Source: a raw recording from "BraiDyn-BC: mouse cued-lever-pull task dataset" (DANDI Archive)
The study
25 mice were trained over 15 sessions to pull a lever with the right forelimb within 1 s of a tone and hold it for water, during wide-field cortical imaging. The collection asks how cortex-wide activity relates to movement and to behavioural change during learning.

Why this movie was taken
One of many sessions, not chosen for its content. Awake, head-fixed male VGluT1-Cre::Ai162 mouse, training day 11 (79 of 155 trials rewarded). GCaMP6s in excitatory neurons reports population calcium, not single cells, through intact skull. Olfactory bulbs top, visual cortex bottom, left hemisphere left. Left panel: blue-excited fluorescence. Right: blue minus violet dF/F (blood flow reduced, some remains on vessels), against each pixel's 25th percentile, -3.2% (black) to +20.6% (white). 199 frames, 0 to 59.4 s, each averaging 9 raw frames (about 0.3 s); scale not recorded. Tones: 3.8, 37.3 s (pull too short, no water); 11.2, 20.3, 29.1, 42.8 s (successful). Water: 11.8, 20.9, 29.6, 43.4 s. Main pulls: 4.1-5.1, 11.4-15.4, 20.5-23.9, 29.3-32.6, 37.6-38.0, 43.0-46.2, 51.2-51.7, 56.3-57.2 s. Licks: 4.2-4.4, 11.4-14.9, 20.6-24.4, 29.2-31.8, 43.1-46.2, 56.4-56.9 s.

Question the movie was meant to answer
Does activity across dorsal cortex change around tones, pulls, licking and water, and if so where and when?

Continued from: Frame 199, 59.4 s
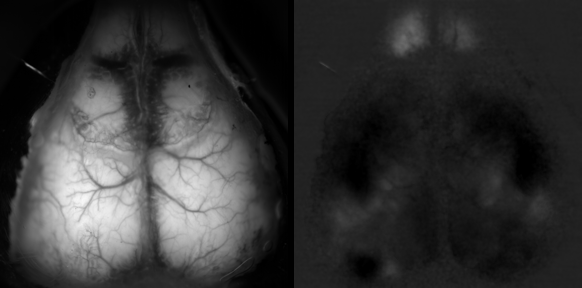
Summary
Excitatory neurons across this awake mouse's cortex alternated between quiet periods, spontaneous bursts and pull-related recruitment, reported by GCaMP6s, whose decay blurs timing. Around pulls (4.5, 11.4-12.6, 21.0, 29.4-30.6, 43.2-43.8 s), frontal motor and somatosensory cortex rose on both sides, probably combining motor command, limb and mouth feedback, and arousal. In the longer, rewarded pulls, activity then contracted into paired medial somatosensory patches (13.5-15.0, 22.5, 31.8, 45.6 s), while the load sensor recorded strong body movement. After release it faded, and frontal or lateral cortex often fell to or below baseline (6.3-7.8, 16.8, 25.8, 59.4 s).

Uncued pulls (51.2, 56.3 s) also engaged frontal and somatosensory cortex. Strong activity without logged action included lateral bursts before tones (18.9-19.5, 28.5, 36.9 s), a posterior burst at 42.6 s, and a visual burst that began at 54.3 s, before a brief lever deflection at 55.2 s. The task was therefore laid over ongoing behaviour or internal state. Midline vessels brightened mainly during pulls, so motion and blood flow contaminate some of the signal.

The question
Partly. Activity clearly changes around pulls: frontal motor and somatosensory cortex rise bilaterally within about 0.3-0.6 s of onset (11.4-11.7, 29.4 s), usually while medial visual cortex lags. The main pulls showed no consistent left bias for the right forelimb; the clearest left-sided rises came around brief second pulls (24.3, 46.5 s). Tone is not required (51.9, 57.0 s), and no separate auditory response could be resolved. Licking usually overlapped pulling; the short pull with no logged licks (38.1 s) shows licking is not needed for medial somatosensory activity. Water followed most initial rises and was absent at 4.5 s, so it did not start them, but a later reward effect, such as in the posterior flare at 43.5 s, cannot be separated. Pre-tone and pre-pull bursts (36.9, 54.3-54.9 s) prevent firm attribution from so few trials.

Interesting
1. Paired medial somatosensory patches appear late in long pulls, after the short pull without water (38.1 s), and after release (57.6-57.9 s). Their 2 s averages follow the body-load sensor closely here (r about 0.9) and in two other sessions of the same mouse (about 0.75-0.8), which favours hindlimb, trunk or posture signals over drinking. Midline vessels follow load almost as well, so some blood or motion signal may be shared. The link to body movement is well supported; whether it is command or feedback is open. Body video, atlas alignment and limb-stimulation mapping would test it.

2. A left somatosensory site just in front of the medial patch, probably forelimb territory, rose far more than its right counterpart around two brief second pulls (to about 15% at 24.3 s and 18% at 46.5 s), but not after releases without one. It is the best candidate here for a signal specific to the right forelimb. Confidence is moderate, from two cases. More repeat pulls, lever force and paw video would test it.

3. A small left posterior visual site is bright alone at 29.1 s and below baseline at 53.1 and 59.4 s. It lies behind the part of the dark core that filled last at 54.6-54.9 s, and otherwise often rises with neighbouring and opposite visual cortex. It could be a higher visual area or retinotopic zone; confidence in its identity is low. Retinotopic mapping and pupil tracking would help.

4. The olfactory bulbs swing between dark (11.7 s) and bright (53.1, 58.5 s) without following pulling or frontal cortex. The swings are present in the blue fluorescence itself, recur in other sessions of this mouse, and were smaller in one anaesthetised mouse. Mitral and tufted cells may track sniffing, but blood or motion could contribute. Confidence is low. Respiration recording and a calcium-insensitive fluorophore control would test this.

